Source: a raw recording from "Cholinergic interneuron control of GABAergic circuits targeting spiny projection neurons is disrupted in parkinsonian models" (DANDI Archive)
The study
The authors ask how striatal cholinergic interneurons, which release acetylcholine, influence GABAergic interneurons that regulate spiny projection neurons, and compare control mice with mouse models of Parkinson's disease.

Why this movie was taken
It is one of many repeated trials, in control and Parkinson's-model mice, collected to measure electrically evoked acetylcholine release; it was not picked for what it shows. A live 280 µm sagittal brain slice from a male C57BL/6 Parkinson's-model mouse (keywords mention dopamine depletion; mouse 1 of its group, slice 4, field 1, trial 2) is imaged by two-photon microscopy in the striatum. GRAB-ACh3.0 is a membrane sensor that brightens when it binds extracellular acetylcholine. Left: fluorescence, fixed contrast. Right: dF/F against the 3 s before the pulse, -20% (black) to +150% (white). The scanned disc is 50 µm across; black corners and central dot are unscanned. The clip runs 0 to 11.82 s (231 frames, about 0.05 s apart). A single electrical pulse is logged at 4.95 s, from a bipolar electrode outside the field. Frames are smoothed in space and over 3 frames in time; fine flicker is photon noise; motion and bleaching are uncorrected. Any drug in the bath is not stated here.

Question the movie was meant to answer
Does the acetylcholine sensor signal change around a single electrical pulse in this field, and if so when, where, how much and for how long?

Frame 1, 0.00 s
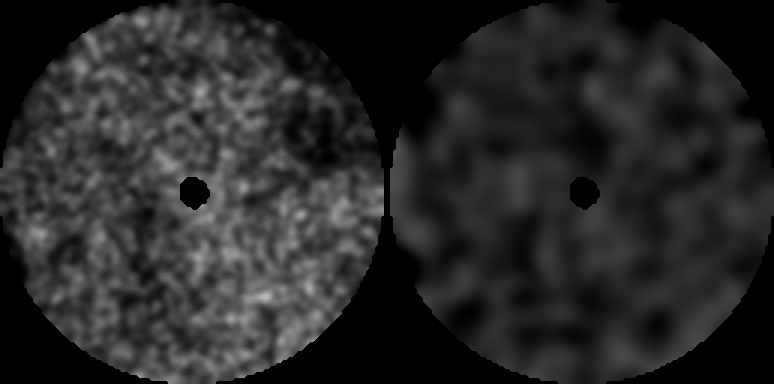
The sensor-bearing membranes of this striatal neuropil are at rest, about five seconds before the pulse. Cholinergic interneurons are only a small fraction of striatal neurons, but their axons branch so extensively (PMC8878708) that even a 50 µm field should contain many release sites. They are known to fire spontaneously, about 3-10 times a second in slices (PMC8878708), and what they release is cleared by diffusion and acetylcholinesterase. GRAB-ACh3.0, built on a muscarinic receptor, reports the acetylcholine that reaches these membranes.

The pulse should depolarise local axons directly, and may also recruit cholinergic cells through glutamatergic inputs, so it tests how much transmitter the network can release at once. In the Parkinson's model, dopamine loss would be expected to weaken D2-receptor restraint on these cells, though one trial cannot show that.

For now, sensor fluorescence is spread as a fine mesh across the field, as expected for thin, intermingled processes. A dimmer patch toward one edge probably marks a cell body or fibre bundle with little sensor membrane. Averaged over the field, dF/F sits only about 3-4% above the reference, and its faint mottling fits photon noise rather than local release. Resting brightness could include some tonic acetylcholine, but it cannot be separated here from the fluorescence of unbound sensor.

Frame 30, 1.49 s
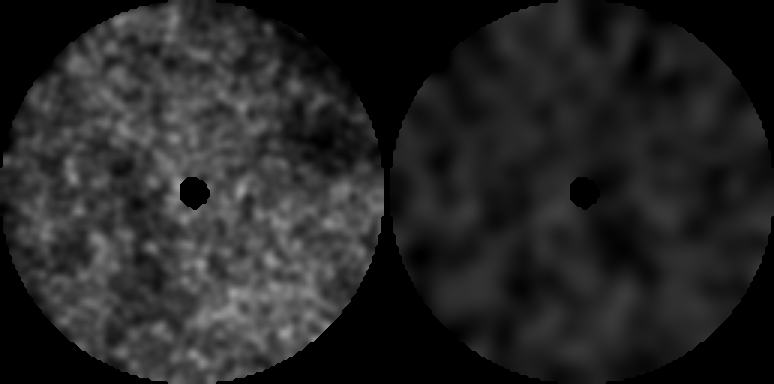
The cholinergic axons produce no release event that stands out from the noise over these 1.5 s. Faint dF/F patches appear in different places and are gone by the next sampled moment, whereas a real transient should outlast such flicker, because clearance of acetylcholine and its unbinding from the sensor should take longer than one frame.

The field average does sag slowly, from about 3-4% above the reference to about 1%. So smooth and shared a decline is most easily read as mild bleaching; a fall in tonic acetylcholine could look the same but would need a cause. It is small, but it means the baseline is not flat.

Quiet here need not mean silent cholinergic axons. If the interneurons are firing spontaneously, unsynchronised release that is quickly cleared would probably give a low, steady level, which a baseline-normalised signal cannot reveal.

The dim patch near the edge keeps its place, as does a weaker dim band beside the centre. That supports fixed anatomy with little sensor membrane, such as a soma or fibre bundle, rather than local loss of acetylcholine.

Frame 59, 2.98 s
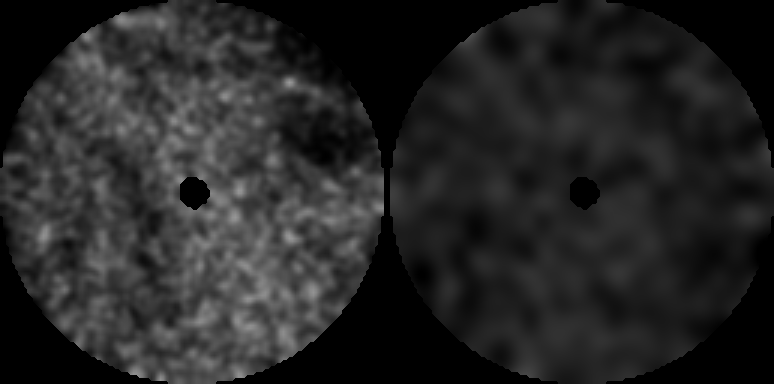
The striatal neuropil remains at its resting acetylcholine level, with no field-wide rise and no local hot spot that lasts from one sampled moment to the next. The small dF/F patches, including one beside the centre at about 1.75 s and another at about 2.7 s, are no larger than the flicker elsewhere.

From about 1.95 s these frames belong to the reference period, so an average near zero is now partly built in. Only a departure within the window would be informative, and none appears. That argues against a large spontaneous burst in which many cholinergic axons release together, which should lift the whole field for several frames. Scattered single-axon release could still be going on below the noise.

The dim patch and band hold their positions, so the tissue has not visibly shifted, leaving a stable baseline so far for judging the pulse about two seconds from now.

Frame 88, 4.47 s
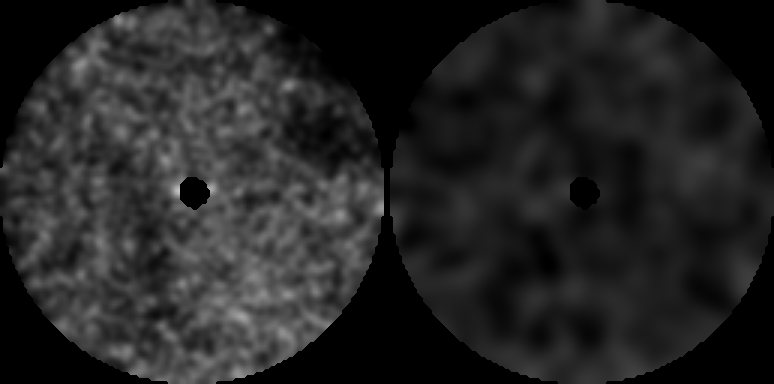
The striatal neuropil is still at its resting acetylcholine level about half a second before the pulse, and the cholinergic axons produce no synchronised release that the sensor can resolve. A faint dF/F streak at about 3.70 s and a small patch beside the centre at about 4.21 s are each gone by the next sampled moment, a quarter of a second later. Neither stands clearly above the flicker elsewhere, so photon noise is the simpler reading, although a very small, brief local release cannot be excluded.

The absence of a build-up matters for what follows: a later rise that starts at the pulse would be hard to blame on a spontaneous burst already under way. Nor is there an obvious recent burst that would have depleted vesicles or left the release sites depressed, although ongoing tonic firing could still set their release probability. The dim, sensor-poor patch and band keep their places, so the same membranes are still being sampled.

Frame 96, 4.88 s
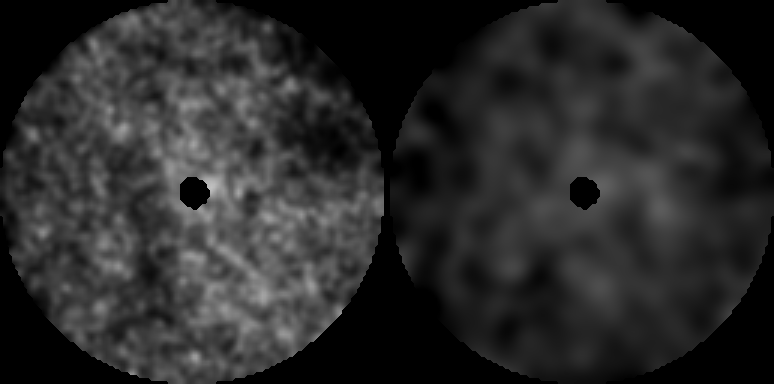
The cholinergic axons give no sign of synchronised release up to 4.83 s. At 4.88 s the sensor then reports a weak rise across the middle of the field, perhaps 10 to 20% dF/F and strongest beside the centre, while much of the rim stays near baseline. It is broader than the earlier isolated patches, but a single frame cannot show that it lasts.

This need not mean that acetylcholine release preceded the 4.95 s pulse. The three-frame smoothing mixes in the following frame, whose scan probably spans the pulse, so the first evoked release can appear slightly early. A spontaneous burst just before the pulse is possible, but it would be a coincidence after such a quiet baseline.

The central bias is not yet evidence of local release sites. If the disc is scanned in a spiral from rim to centre, which is a guess, central membranes would be sampled later and show the rise first. Later frames should show whether the rim catches up.

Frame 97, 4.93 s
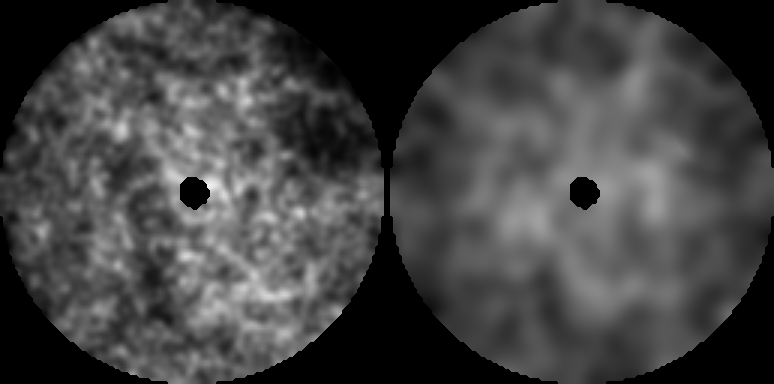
The cholinergic axons now appear to be releasing acetylcholine together across the field. Sensor dF/F has climbed in one 0.05 s step to roughly 40-60% over the middle, with patches near 80%, and the rim has begun to rise too, to about 15-35%. This growth supports reading the weak rise at 4.88 s as the leading edge of the evoked response. The frame's scan probably spans the 4.95 s pulse, and smoothing mixes in the next one, so the true onset is sharper than it looks.

A rise this fast and widespread fits a near-simultaneous volley in many axon branches, with acetylcholine spreading between closely spaced release sites before cholinesterase clears it. Direct axon excitation is the likeliest trigger, but recruitment through glutamatergic inputs cannot be separated at this frame rate.

The rim's lag fits the suggested scan order, though a real regional difference remains possible. The brighter patches flanking the centre may lie near release sites, but must persist to count.

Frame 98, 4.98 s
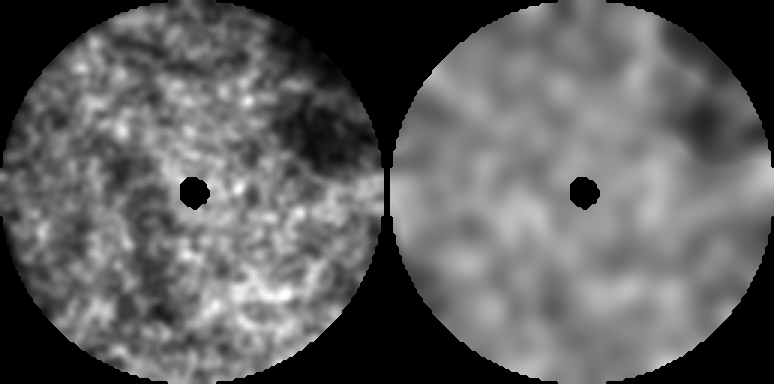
The evoked acetylcholine wave now fills the neuropil: within another 0.05 s, sensor dF/F has reached roughly 60-80% across most of the field, with patches near 100-110%. The rim has nearly caught up, at about 63% against about 80% in the middle, which favours scan timing over a real central source as the reason for its lag. Near-uniform filling fits a volley in many intermingled cholinergic axons, their released acetylcholine overlapping between sites faster than it is removed. Sensor activation probably takes tens of milliseconds, so the rise need not mean that release is still going on.

The sensor-poor patch near the edge stays much lower, around 10-30%. Its resting fluorescence is only about a fifth of that in the surrounding neuropil. If it is a soma or fibre bundle, it has little sensor membrane to respond, and background light there would dilute dF/F; low dF/F therefore does not prove that less acetylcholine arrives.

The brighter patches flanking the centre persist, but neighbouring smoothed frames share data, so they are not yet secure release hot spots.

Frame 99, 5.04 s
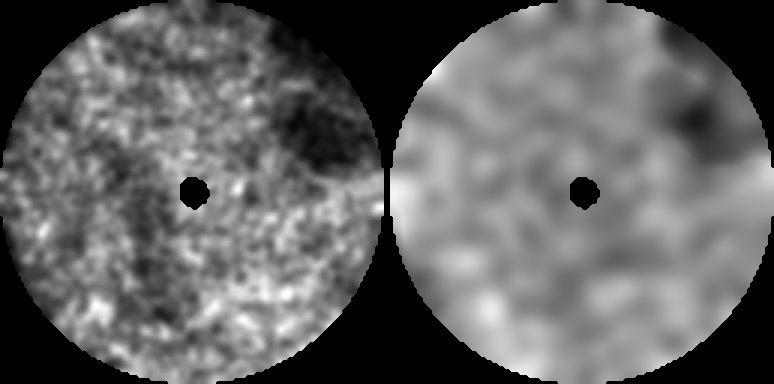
The evoked acetylcholine response reaches its field-wide peak, about 75% on average, and its growth has become uneven. Over the middle, sensor dF/F has already slipped from about 80% to 70%, while the rim still climbs from about 63% to 77%, with patches near 120-140%. A turnover so soon after the pulse fits one brief cholinergic volley rather than continuing release, with loss of acetylcholine from the membranes now beginning to outpace new binding.

The rim's further gain need not mean acetylcholine is spreading outward. In the 4.98 s frame, smoothing probably still mixed pre-pulse rim data into the average; that contribution should now be gone. The strongest patch, just inside the rim, was already brighter than its surroundings and has grown. Low resting fluorescence does not explain it, because its membranes rest at least as bright as their neighbours and gain about twice as much absolute signal; a nearby cluster of release sites is possible. A second patch rests dimmer, so its dF/F may be partly inflated.

The patches flanking the centre have softened, weakening the earlier suggestion that they mark release hot spots. The sensor-poor patch still responds little, around 5-30%.

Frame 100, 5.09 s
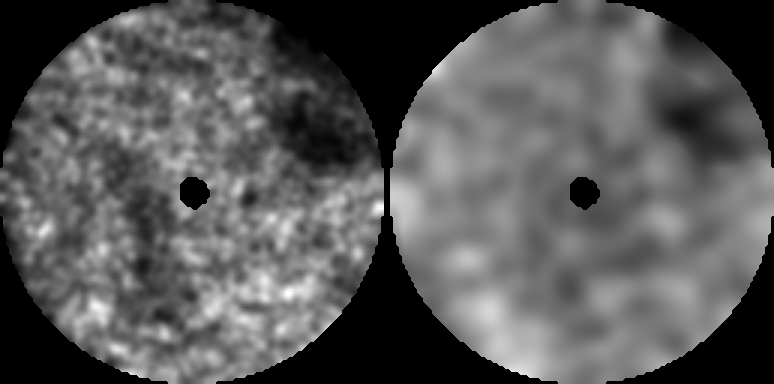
The evoked acetylcholine signal has passed its peak and started to fall, about 0.14 s after the pulse. Sensor dF/F over the middle has eased from about 70% to roughly 55%, and the brightest membranes near the rim from about 120-140% to 110-125%. The drop is shared across most of the neuropil, so it is larger in extent than patch-to-patch flicker. It fits a single cholinergic volley that has ended, with diffusion and cholinesterase removing transmitter faster than any remaining release supplies it. Because bound acetylcholine leaves the sensor with some delay, free transmitter has probably fallen further than the signal shows.

The rim still reads higher than the middle, about 65%. If rim membranes are scanned earlier in each frame, they would also appear less advanced in decay. Patches on one side keep their lead, and for the strongest of them the large absolute gain favours greater local release or denser responsive membrane over a weak baseline. The sensor-poor patch stays low.

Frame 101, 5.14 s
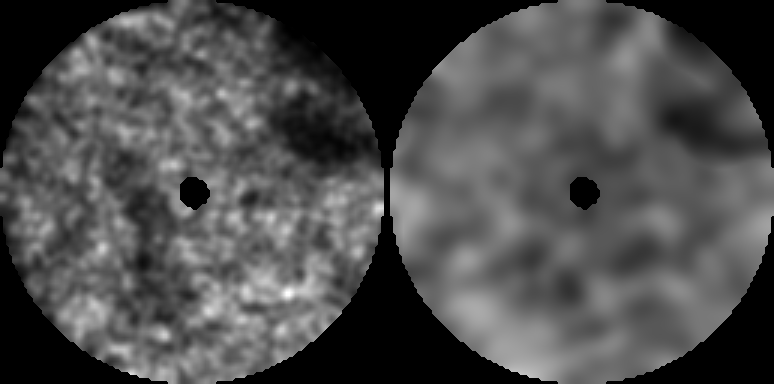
The acetylcholine signal is now falling quickly across the neuropil, with no sign that the cholinergic axons are sustaining or renewing release. In 0.05 s, sensor dF/F over the middle drops from about 55% to roughly 40%, and the brightest rim patches from about 110-125% to 80-100%. Diffusion and cholinesterase are probably clearing the free transmitter, while bound acetylcholine leaves the sensor.

The field loses about a quarter of its signal per frame, which gives an early decay constant near 0.2 s. Acetylcholine cannot be staying on the sensor much longer than that in this phase.

The patches near the rim keep their lead but fall along with their surroundings. That gives no support for prolonged local release; stronger initial release or denser responsive membrane could explain the strongest, and smoothing still carries some shared data. The sensor-poor patch remains lowest, near zero to 20%.

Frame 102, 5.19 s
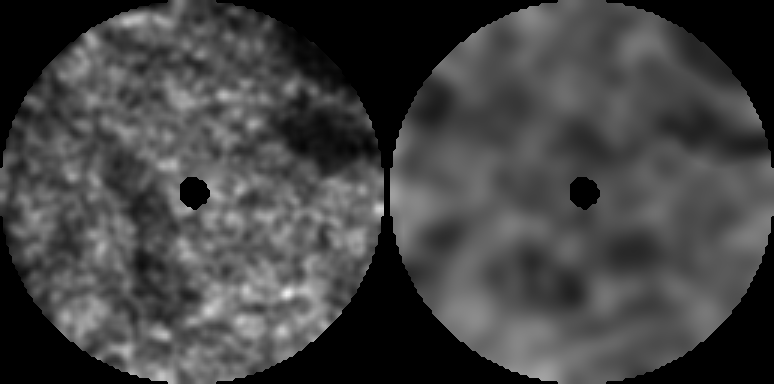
The acetylcholine transient keeps collapsing about 0.24 s after the pulse, and the cholinergic axons show no second wave of release. Over the middle, sensor dF/F falls from about 35-50% to roughly 25-40%, less than half its peak. The absolute drop is smaller than in the previous step, but the proportional loss is similar, roughly a quarter. That fits near-exponential decay, with cholinesterase probably removing most free transmitter and sensor unbinding increasingly setting the pace.

The fall now looks patchier: small areas beside the centre and near the rim dip to about 0-15%, while the strongest rim membranes hold near 60-75%. Faster local clearance is possible, but as the shared signal shrinks, photon noise makes up more of the contrast, so these dips must persist to count. The rim patches on one side still keep their lead as they fade, more consistent with a scaled response than with prolonged release.

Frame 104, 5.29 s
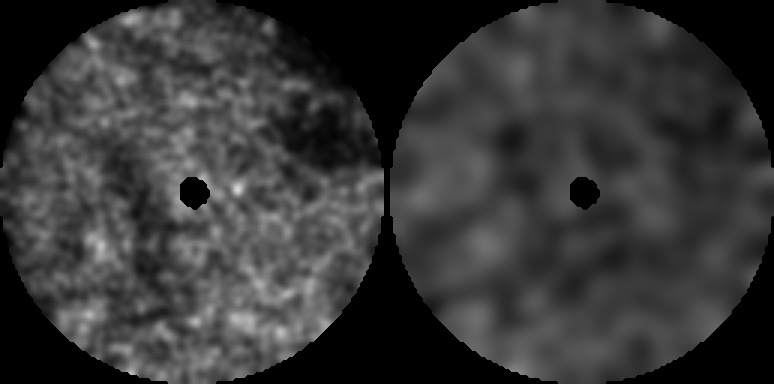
Acetylcholine sensor activation keeps draining from the neuropil about 0.34 s after the pulse, and the cholinergic axons show no renewed release. Sensor dF/F over the middle falls over 0.1 s from about 25-40% to roughly 10-25%, so most of the peak response is gone but the field is still above baseline. Losing rather more than two fifths in this interval fits the earlier estimate of a decay constant near 0.2 s, with no slow tail yet apparent. Diffusion and cholinesterase have probably already removed most free transmitter, leaving sensor unbinding to set much of the pace.

Several of the low patches seen at 5.19 s have filled in or shifted, and new ones appear elsewhere, which favours noise over faster local clearance. Much of the rim's lead has faded too. Membranes in one rim patch, and in another between it and the centre, still read about 40-50%, but shared smoothed frames make this weak evidence for lingering acetylcholine. The sensor-poor patch, near zero to 10%, now barely stands out in dF/F.

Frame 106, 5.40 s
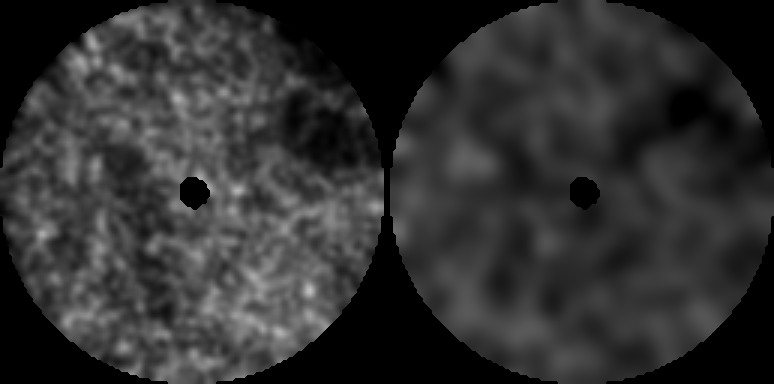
The acetylcholine response is in its last faint stretch about 0.45 s after the pulse, with sensor dF/F over the middle easing from about 10-25% to roughly 5-20%. The steps are now small, as expected when decay is proportional to what remains; a slightly slower tail is possible but cannot be separated from noise here. With most free acetylcholine probably already hydrolysed, this residue may largely reflect transmitter leaving the sensor.

The sensor-poor patch dips to about -10 to -20%. That need not mean acetylcholine has fallen below its resting level: with so little resting fluorescence, a small photon deficit becomes a large negative dF/F. Cholinergic interneurons are known to pause after synchronous activation, but a pause that lowered tonic acetylcholine should pull the whole neuropil below baseline, and most of it is still slightly above.

One patch between rim and centre keeps about 35-45% through this interval, but the end frames still share smoothed data, so lingering local acetylcholine remains unproven.

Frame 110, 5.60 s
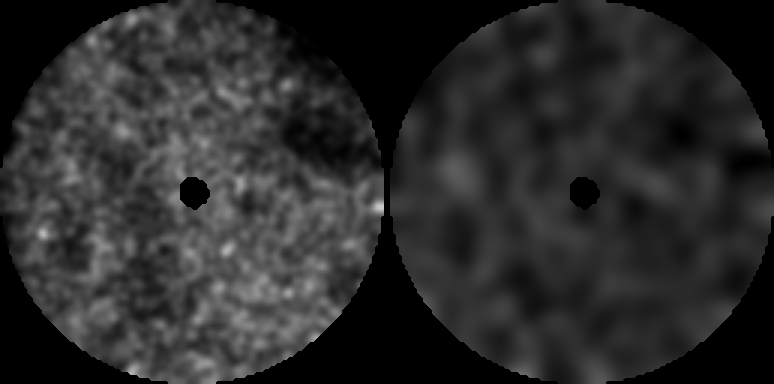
The acetylcholine transient is entering a slower tail about 0.65 s after the pulse, with no sign that the cholinergic axons release again. The field average eases from about 13% to 7%, losing only about 10-15% of itself per frame instead of the earlier quarter. A decay constant near 0.2 s would leave only about 3-4% dF/F by now. The excess is shared across rim and middle, so it is not patch noise. It may be residual transmitter spreading away from release sites, a little late asynchronous release, or sensor that unbinds slowly; the movie cannot tell these apart.

The membranes between rim and centre that read 35-45% at 5.40 s drop to about 20% by 5.50 s, then return to about 35% by 5.60 s, at nearly the same place, while the field around them is at 7-10%. The interruption allows noise, but repeated excess at one site also leaves room for a pocket of lingering acetylcholine or a brief local release.

The sensor-poor patch partly recovers from its negative dip, as expected of noise on weak fluorescence. No field-wide undershoot appears, so a pause in tonic release, if present, is not resolved here.

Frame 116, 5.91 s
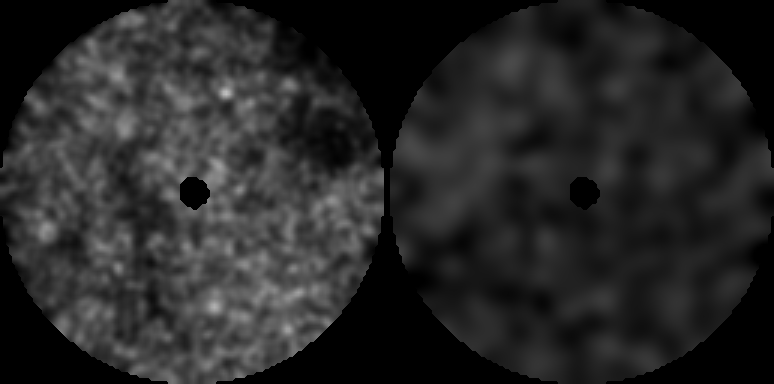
The slow tail of the acetylcholine response is still draining almost 1 s after the pulse, and the cholinergic axons show no second release. The field average has eased from about 7% to 3% over these 0.3 s. Because the resting signal was already sagging to about -1.5% before the pulse, probably through bleaching, this leaves perhaps 4% of real excess, far more than the frame-to-frame noise of the field average (under 1%). The excess is small enough to be hidden in any single patch, where dF/F scatters between about -10 and 15%.

Membranes partway between the centre and rim, around the patch that read about 35% at 5.60 s, stay raised at roughly 15-20%. The excess recurs in frames too far apart to share smoothed data, so pure photon noise is a poor explanation. The tissue has hardly moved sideways (about 0.1 µm at most), which makes drift unlikely too; lingering acetylcholine or a weak local release is possible.

A negative dip beside the centre at 5.76-5.81 s has largely filled in. Without a field-wide undershoot, no pause in tonic release is resolved.

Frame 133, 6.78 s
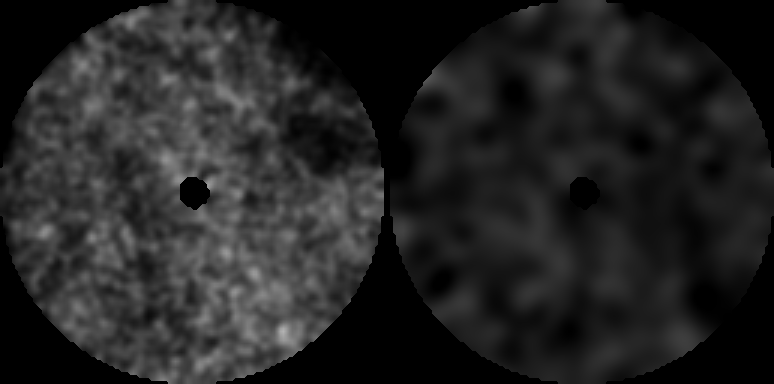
The last of the evoked acetylcholine signal fades and the neuropil reaches its resting level about 1.5 s after the pulse, with no second release that the sensor resolves. The field average falls smoothly from about 3% at 5.91 s to about -1% by 6.4 s and then levels off. The decline is shared across rim and middle and the pre-pulse sag was slower, so most of it is the end of the response rather than noise.

The excess partway between centre and rim reaches 15-20% until about 6.0 s, then merges with its surroundings by 6.1 s. It therefore outlasted the main transient by a few hundred milliseconds but was not a lasting pocket of acetylcholine. Brief patches beside the centre at 6.22 and 6.63 s occupy different sites and are no stronger than ordinary flicker.

Membranes around the sensor-poor band read low from 6.06 to 6.37 s, then recover by 6.48 s; weak fluorescence could explain that dip. A pause in cholinergic firing should instead lower the whole neuropil, and the average settles without dipping below the pre-pulse trend. The sensor could still miss a pause if tonic acetylcholine is already near its detection limit.

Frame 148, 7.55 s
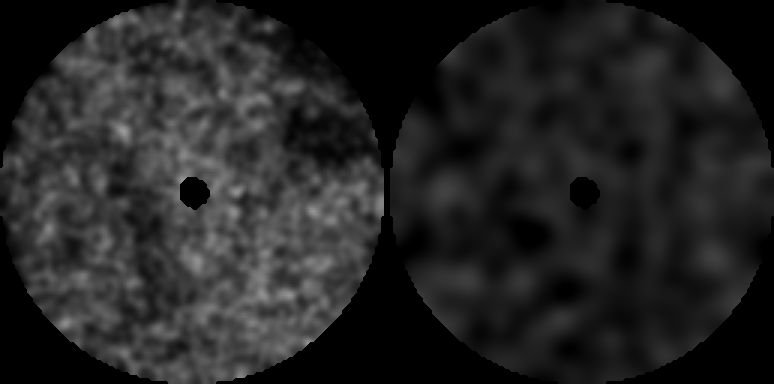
The striatal neuropil stays at its resting acetylcholine level through 2.6 s after the pulse, and the cholinergic axons show no second synchronised release. Sensor dF/F over most of the field remains within about -10 to 10%. A raised area near the rim at 7.19 s and a streak between centre and rim at 7.40 s, each perhaps 20-30%, fade or change shape by the next sampled moment, as expected of photon noise.

In other work, cholinergic interneurons pause after excitation, an effect promoted by dopamine through D2 receptors (PMC12187130), and may fire a rebound. Neither a field-wide dip nor a rebound is resolved here, although unsynchronised firing could have resumed below the noise. The absence of repeated release suggests that one pulse did not set off self-sustaining activity among the cholinergic axons here.

The resting signal keeps sagging slowly, to about 2% below the pre-pulse reference and 5-6% below the start. Bleaching is the simplest cause, since the decline began well before the pulse; it is too smooth to hide a sizeable response. The sensor-poor patch and band keep their places, so the same membranes are still being sampled.

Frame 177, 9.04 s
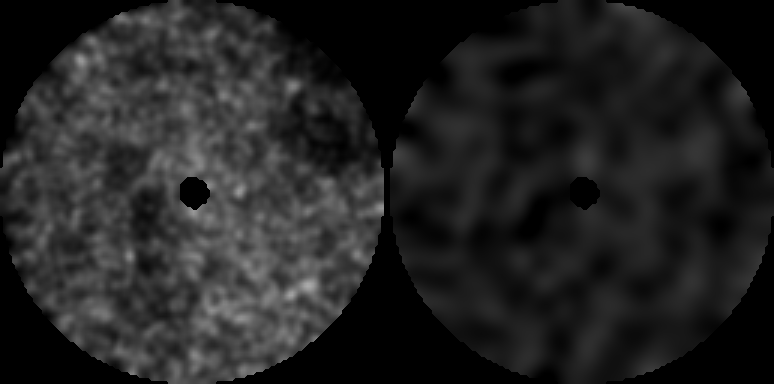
The striatal neuropil remains at its resting acetylcholine level through 4.1 s after the pulse, and the cholinergic axons produce no second synchronised release. The field average sags a further 1-2%, to about -3.5%, as expected of slow bleaching, and the small raised patches change site from one sampled moment to the next, as photon noise would.

The exception is a dip to about -15 or -20% along the sensor-poor band beside the centre. It appears at 7.55-8.07, 8.53 and 9.04 s but is weak or absent at 8.33 and 8.79 s. With the similar dip at 6.06-6.37 s, this recurrence is somewhat more than random flicker would readily give. Sideways drift is unlikely, because the surrounding structure has not moved, and steady bleaching would not come and go. Noise exaggerated by weak fluorescence, perhaps with a slight change of focus, is the likelier cause; a local fall in tonic acetylcholine is harder to support, because the neighbouring membranes do not follow and diffusion should blur such a narrow deficit. A pause in cholinergic firing would probably lower the whole field, which again is not seen beyond the slow sag.

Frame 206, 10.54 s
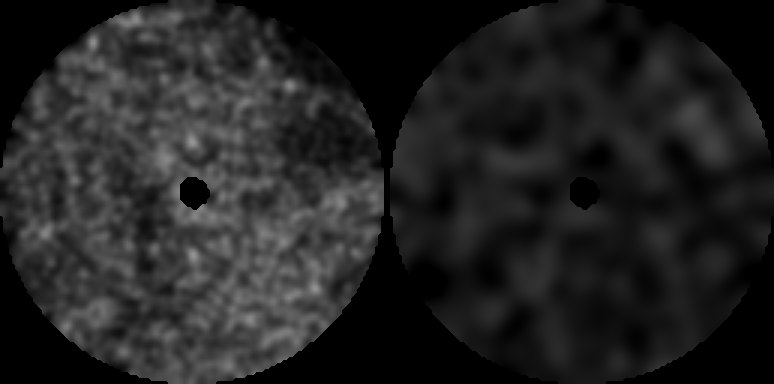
The striatal neuropil stays at its resting acetylcholine level through 5.6 s after the pulse, and the cholinergic axons produce no second synchronised release. Sensor dF/F over most of the field lies within about -15 to 10%, centred near -3% because of the slow sag, with no late rebound or abrupt field-wide undershoot.

The dips around the sensor-poor band do not hold one shape or place. They are weak at 9.30 s, form a narrow streak beside the centre at 9.56 s, then appear as separate spots at 9.76 and 10.28 s. Averaged over this stretch, the band's membranes are back in step with the rest of the field. This strengthens the reading that noise magnified by weak resting fluorescence is enough, and a sustained local fall in acetylcholine looks less likely still. The sensor-poor patch near the edge shows the opposite swing, reading about 20-30% in part at 10.54 s, which low baseline fluorescence would also exaggerate. That rise is seen at only one sampled moment, so it is not evidence of local release.

